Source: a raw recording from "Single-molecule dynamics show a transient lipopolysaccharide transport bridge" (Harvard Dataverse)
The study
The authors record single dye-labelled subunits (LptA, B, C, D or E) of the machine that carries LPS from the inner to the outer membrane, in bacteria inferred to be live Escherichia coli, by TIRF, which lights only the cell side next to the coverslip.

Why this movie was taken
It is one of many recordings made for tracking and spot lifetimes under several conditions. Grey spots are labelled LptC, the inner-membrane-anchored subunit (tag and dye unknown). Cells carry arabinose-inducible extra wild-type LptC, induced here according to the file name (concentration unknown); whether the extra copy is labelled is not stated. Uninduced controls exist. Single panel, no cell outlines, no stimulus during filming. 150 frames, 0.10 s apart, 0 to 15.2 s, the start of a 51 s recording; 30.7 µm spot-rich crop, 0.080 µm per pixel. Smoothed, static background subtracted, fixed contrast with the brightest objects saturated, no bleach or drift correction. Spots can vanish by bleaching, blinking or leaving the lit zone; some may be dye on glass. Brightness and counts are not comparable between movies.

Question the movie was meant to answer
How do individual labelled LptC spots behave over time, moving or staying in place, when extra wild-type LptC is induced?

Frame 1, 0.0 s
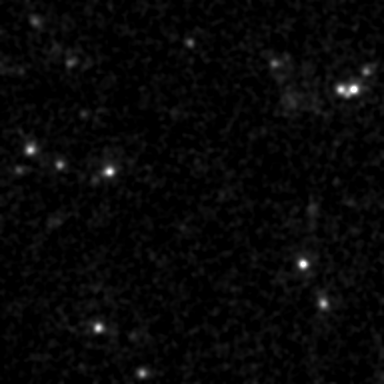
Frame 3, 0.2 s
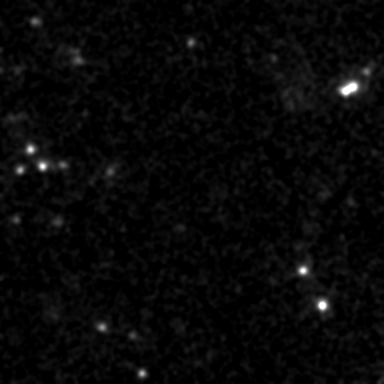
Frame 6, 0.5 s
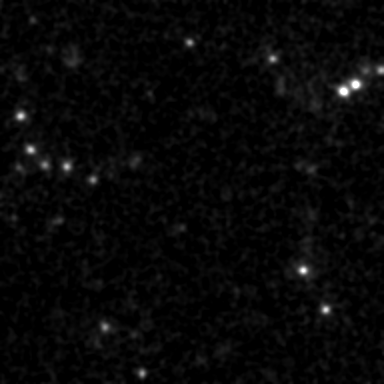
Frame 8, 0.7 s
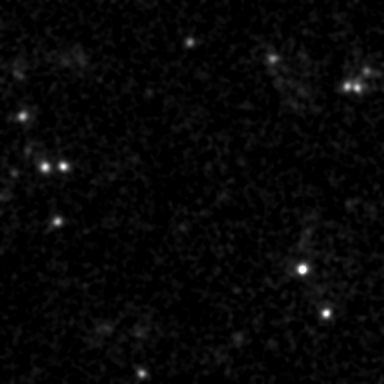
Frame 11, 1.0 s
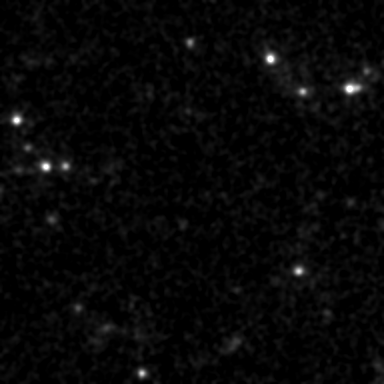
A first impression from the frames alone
Faint LptC signals blink on and off at exactly fixed points, and the notes never mention them. At least three weak spots return at what looks like the same position to about one pixel (roughly 0.1 µm). The right-hand one is visible near 1.0-1.5, 8.2, 9.9-11.2 and 12.5 s. The left-hand one is visible near 0.0-0.2, 7.8-9.5 and again at 13.4-14.7 s. The mid-field one is visible repeatedly between about 0.4 and 4.3 s. They are steadier in position than compact LptC on cells, yet unlike the two constant spots they flicker. This would be direct evidence in this movie for dark states, or repeated binding at fixed points, and it affects how every loss and return is read. Blinking dye on glass is the simplest explanation. LptC in a bridge to an almost immobile outer-membrane partner is possible but less likely, because no haze surrounds them. Static-background subtraction could also turn a steady point into a flickering one.

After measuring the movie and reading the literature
One fixed off-cell speck truly blinks
Of three faint fixed specks away from the visible bacteria, one switches fully on and off several times, one dips once and then goes out for good, and one stays dimly lit with brief flashes, which is what dye or debris stuck to the glass would do.

The tests that would settle the cause, dye-only glass and the raw recording, cannot be run here, and the source paper could not be opened. What follows establishes behaviour, not identity.

The question is whether loss and return of a spot in these films must mean unbinding and binding, or whether a label can go dark in place. The reader named three faint flickering points. All are real, but only one of three does what was claimed. The left point has five bright periods at one place, dark to background between them, one gap lasting almost six seconds. No permutation of its trace is as persistent. The middle point has one bright period with a two-frame dip, then permanent loss at about 4.6 s: it looks like bleaching and fails the return test. The right point never goes fully dark on average; it is a dim steady emitter with bursts, one of them a single frame four times its usual brightness.

All three are nearly as still as expected for immobile spots of that brightness, slightly above for left and mid. Most compact spots on cells wander more, but a few are equally still, so stillness is not proof. No cell-like haze surrounds left or mid.

Could processing have made this? Subtracting one constant image cannot switch a point on and off, and the left and middle points reach their neighbours' level when dark. The right point sits in a slightly low area, so its baseline is less secure. Smoothing and twofold enlargement lower the effective resolution but do not mix frames: background is uncorrelated between frames (0.004). Uncorrected drift, about 0.5 px late in the film in both constant spots, explains part of the left point's position spread. Only 15 of 51 s were seen, so the middle point could return later. Selecting a spot-rich crop makes counts meaningless as rates.

Noise easily imitates repeated return: loose counts in real films barely exceed frame-shuffled ones. With persistence required, candidates remain in four of five other films, including both uninduced controls, and none in one induced film. Re-testing kept most, several weakly. They lie outside outlined cells where outlines exist.

Blinking dye on glass is the simplest account, and immobilised rhodamines are known to show dark periods over this range (PMC10821931). Separate molecules landing on one site remain possible, especially for the right point. A transport bridge is unlikely. Whether labels inside cells go dark this way was not tested, so the finding supports a caution about off-cell tracks, not a correction to LptC lifetimes.

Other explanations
1) Subtraction artefact: a constant image cannot switch a point; left and mid go to neighbour level with no hole. <3% for these two. For right, the surroundings are somewhat low (ring 2.16 against 2.72 +/- 0.29), so its baseline is less certain, though its flashes cannot arise this way. 2) Noise on a steady point: rejected for left and mid; it explains (236,289) and (342,237), BIC favouring one state where tested (236,289), and some of right's flicker. 3) Repeated landing of different molecules at one sticky site: about 15% for left, 40% for right (amplitudes about 40 to 162). 4) LptC in a bridge to a nearly immobile partner in an unseen cell: <3%; no haze, but this movie has no outlines, and dark unlabelled cells exist in other movies. 5) Lamp or focus: constant spots do not brighten with the flashes; at frame 81 the top one was dimmer (49 against mean 73).

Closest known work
Nearest opened: PMC10821931 (passages). Rhodamine dyes immobilised on glass blink, with cited earlier work giving on and off events from tens of milliseconds to hundreds of seconds. Same: fixed emitters on glass, second-scale dark periods. Differs: known purified dyes, confocal, 10 ms bins, anoxic. PMC7536177 (passages): organic and protein fluorophores held on lipid bilayers blink over several seconds and non-specific glass binding and false positives are explicitly controlled. Differs: photoswitchable labels, no bacteria. PMC6536506 (opened for glass/blink words, no match). PMC7089978 (not opened): dye-dependent surface adhesion. New here: only that one such blinker, plus candidates, is present in this LptC dataset.

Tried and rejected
Loose multi-episode counting: real 4-19, frame-shuffled 4-15 per movie (main 7 against 7), so not evidence. Even in the second screen, sites with >=2 episodes before the autocorrelation criterion were no commoner than shuffled in 5 of 6 movies (e.g. main 6 against 6.6). Synthetic scatter of 0.3-0.4 px was below measurement, i.e. against immobility, but also too low for the constant spots (0.20-0.34 px measured, 0.08-0.12 synthetic), so scatter was recalibrated on them. This assumes those spots are immobile. Site-to-cell distances pool near-noise sites and are weak. Right point as a cell pole: nearest haze about 1.2-1.4 um away, not supported.

